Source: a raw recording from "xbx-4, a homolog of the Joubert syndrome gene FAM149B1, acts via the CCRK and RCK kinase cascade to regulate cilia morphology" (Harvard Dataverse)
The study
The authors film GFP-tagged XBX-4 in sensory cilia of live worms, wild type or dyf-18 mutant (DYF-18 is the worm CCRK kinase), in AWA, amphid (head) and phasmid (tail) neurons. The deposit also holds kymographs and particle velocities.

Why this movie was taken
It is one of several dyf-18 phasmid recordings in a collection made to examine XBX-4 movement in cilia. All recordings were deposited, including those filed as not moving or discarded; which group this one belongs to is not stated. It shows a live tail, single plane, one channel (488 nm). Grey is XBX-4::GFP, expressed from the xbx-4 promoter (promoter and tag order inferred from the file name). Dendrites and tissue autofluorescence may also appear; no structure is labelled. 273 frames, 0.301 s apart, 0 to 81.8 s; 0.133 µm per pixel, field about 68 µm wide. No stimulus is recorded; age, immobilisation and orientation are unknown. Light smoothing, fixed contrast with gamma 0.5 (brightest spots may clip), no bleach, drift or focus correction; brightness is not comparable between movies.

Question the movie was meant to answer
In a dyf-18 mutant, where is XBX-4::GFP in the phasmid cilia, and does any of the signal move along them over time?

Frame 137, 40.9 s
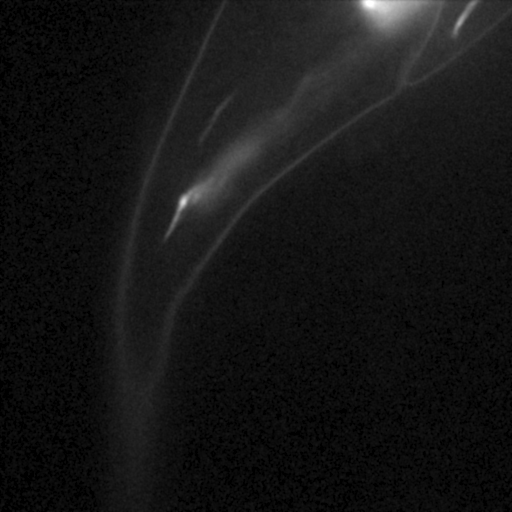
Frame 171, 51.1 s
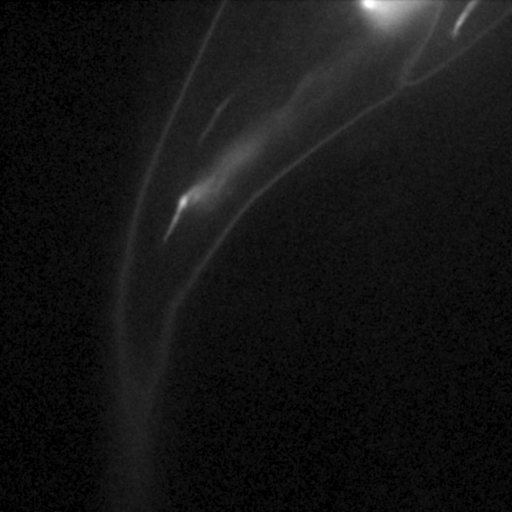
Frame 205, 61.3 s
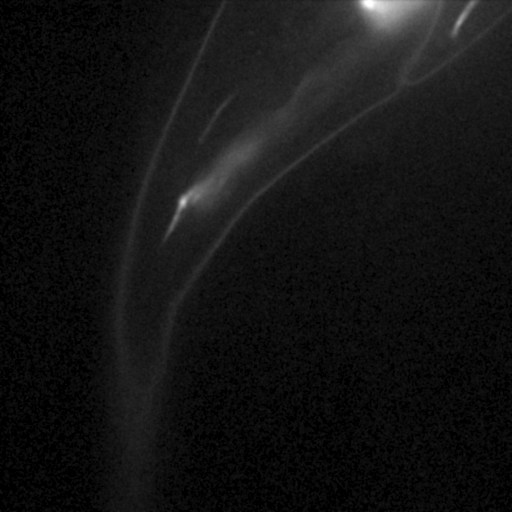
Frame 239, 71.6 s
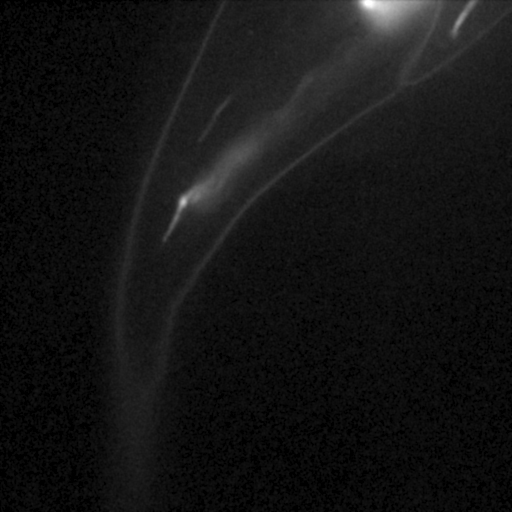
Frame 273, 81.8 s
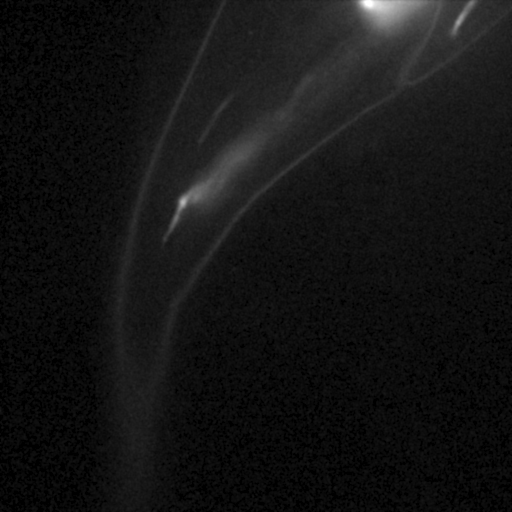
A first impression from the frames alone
XBX-4 packet runs steadily outward at about 0.29 µm/s in a dyf-18 cilium. In the notes' measurements, one packet leaves the proximal shaft at 52–54 s, passes 2.4 µm at 57 s and 4 µm at 61 s, and slows near 5.2 µm at 67 s. The base stays put throughout. Near-constant speed over about 4 µm without broadening suggests a motor rather than diffusion. In other work, wild-type middle-segment IFT runs near 0.7 µm/s, so this is less than half that. XBX-4 may ride slowed trains, hop on and off normal trains, or use a different carrier. The packet is only about a sixth above the local pool, and this is one cilium, so no effect of DYF-18 loss is shown.

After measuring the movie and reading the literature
Ciliopathy protein moves slowly in two mutant worms
In two of four filmed worms lacking the kinase DYF-18, small clumps of the cilium protein XBX-4 moved steadily outward along a tail cilium at about 0.35 to 0.4 micrometres per second; such slow clumps were not found in two normal worms, but too few worms were filmed to blame the missing kinase.

What could not be tested comes first: no second colour, no rescue, no authors' velocity table, and too few worms. The motor, the IFT train and the causal role of dyf-18 are therefore inferred.

The packet is real. A compact band of XBX-4::GFP runs outward along this dyf-18 phasmid cilium from about 1.6 µm at 54 s to 5.2 µm at 67 s. The base stays within 0.25 px, flanking strips are blank, and the track scores 1.82 where 40 shuffles reach at most 1.18. The steady speed is 0.35-0.36 µm/s; the first reader's 0.29 includes the late slowing. Its width stays at 0.31-0.35 µm, unlike a diffusing pool. An earlier scan was less decisive: above the 95% null but below the largest shuffle. It is one event; no other track in this movie clearly beats the null.

Slow tracks recur in one of three other dyf-18 movies: two in movie 156, at 0.42 and 0.39 µm/s, with nothing at that speed beside the cilium. That is 3 tracks in 2 of 4 dyf-18 worms. The other two, 171 and 183, show none, although single artificial packets were recovered in 8 of 8 trials per cilium; 183 even has one borderline fast track, 0.87 µm/s.

Neither wild-type worm shows slow motion, and artificial slow packets added to those recordings were recovered 8 of 8 times. Wild type 222 shows outward motion at 0.74 µm/s, z 9.7, above its flanks, though one segment peaks at 0.55. Wild type 224 does not count: its peak near 0.9 µm/s is no stronger than a flanking strip or inward motion. The speed comparison thus rests on two dyf-18 worms against one wild type, and differences between worms could explain it.

Slow IFT is still the most likely account. DYF-18 activates DYF-5; in dyf-5 mutants IFT travels with kinesin-II, and by its title Burghoorn 2007 reports slower kinesin-2. Transition-zone slowness is limited to about the first micrometre in wild type, so it does not fit. Hopping on and off normal trains, or dim fast trains (8% ones were barely recoverable), remain possible.

The novelty is low. The deposit holds the authors' own velocities for both genotypes, the paper could not be opened, and Yi 2018, known by title, already links this kinase to kinesin-2 motility.

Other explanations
1) XBX-4 hopping on and off normal-speed trains: about 20%. For: kinesin-II's switching on and off trains lowers its apparent speed in wild type. Against: the packet stays compact. 2) Normal-speed trains also present in dyf-18 but dim: not excluded; injected 0.8 µm/s packets at 8% gave only z 3.0 in the main movie, and 183 has one borderline 0.87 µm/s track. 3) Worm health, mounting, temperature or cell identity rather than genotype as the reason for slow speed: about 35%; not testable with 2 positive dyf-18 worms and 1 clear wild type. 4) Transition-zone slowness: about 3%; reported only for the first ~1 µm, while this run spans 1.6-5.2 µm. 5) Free diffusion: under 3%; sigma 0.31-0.35 µm over 10 s. 6) Drift, focus, noise: under 2%; still base, blank flanks.

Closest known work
Nearest opened: PMC4171540, which restates that in worm dyf-5 mutants IFT travels with kinesin-II and kinesin-II enters the distal segment; same pathway, but DYF-5 not DYF-18, no XBX-4, and its own data are mammalian. Left as new relative to it: XBX-4 itself moving slowly in two dyf-18 worms, which the deposit's authors probably already measured. Also opened: PMC11043347, wild-type phasmid motors, slow in the transition zone and faster beyond, no kinase mutant; PMC9391949, places XBX-4 and DYF-18 upstream of DYF-5, no speeds in the passages read; PMC3555793, kinase knockdown and IFT speed in mammalian cells; PMC13126320 (passages), xbx-4 behaviour; PMC11217292, no mention of dyf-18. Not opened: PMC8692433 (source) and Burghoorn 2007 PMC1855366, both unavailable; Yi 2018 Traffic, title only, MAK and CCRK kinases regulate kinesin-2 motility in worm cilia, probably the closest of all.

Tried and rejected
A straight fit over 54-66 s gave 0.23 µm/s but jumped onto the second patch and was rejected. The -1.54 µm/s hit at 0 s is a bleaching edge, also in background. Peaks above about 1.4 µm/s in aligned movies are whole-cilium jitter (inferred from vertical bands). Inward motion in the main movie (z 3.7, background up to 3.2) is not claimed. A 0.18 µm/s track in 156 (1.09, null 95% 0.97) is unexplained and close to a horizontal alignment band. The second trace in 156 shares its distal shaft with the first and is not counted; its track at 0.42 µm/s (34.6 s) is the same event. The second wild-type cilium of 222 was too dim. My first version treated both wild-type movies as showing 0.8-0.9 µm/s; the flanking-strip control removed movie 224.

Could processing have made it? The movie has 0.8 px smoothing, gamma 0.5 (undone here) and no alignment; no clipped pixels in the cilium region. Kymographs average across about 6 px and subtract a slow baseline. The same steps gave no diagonal in flanking strips, and shuffled data did not reach the event's score, so a made-up diagonal is unlikely. Single-plane imaging could hide focus changes along the cilium. Movies 156, 171, 183, 222 and 224 were aligned by the authors, which adds jumps.

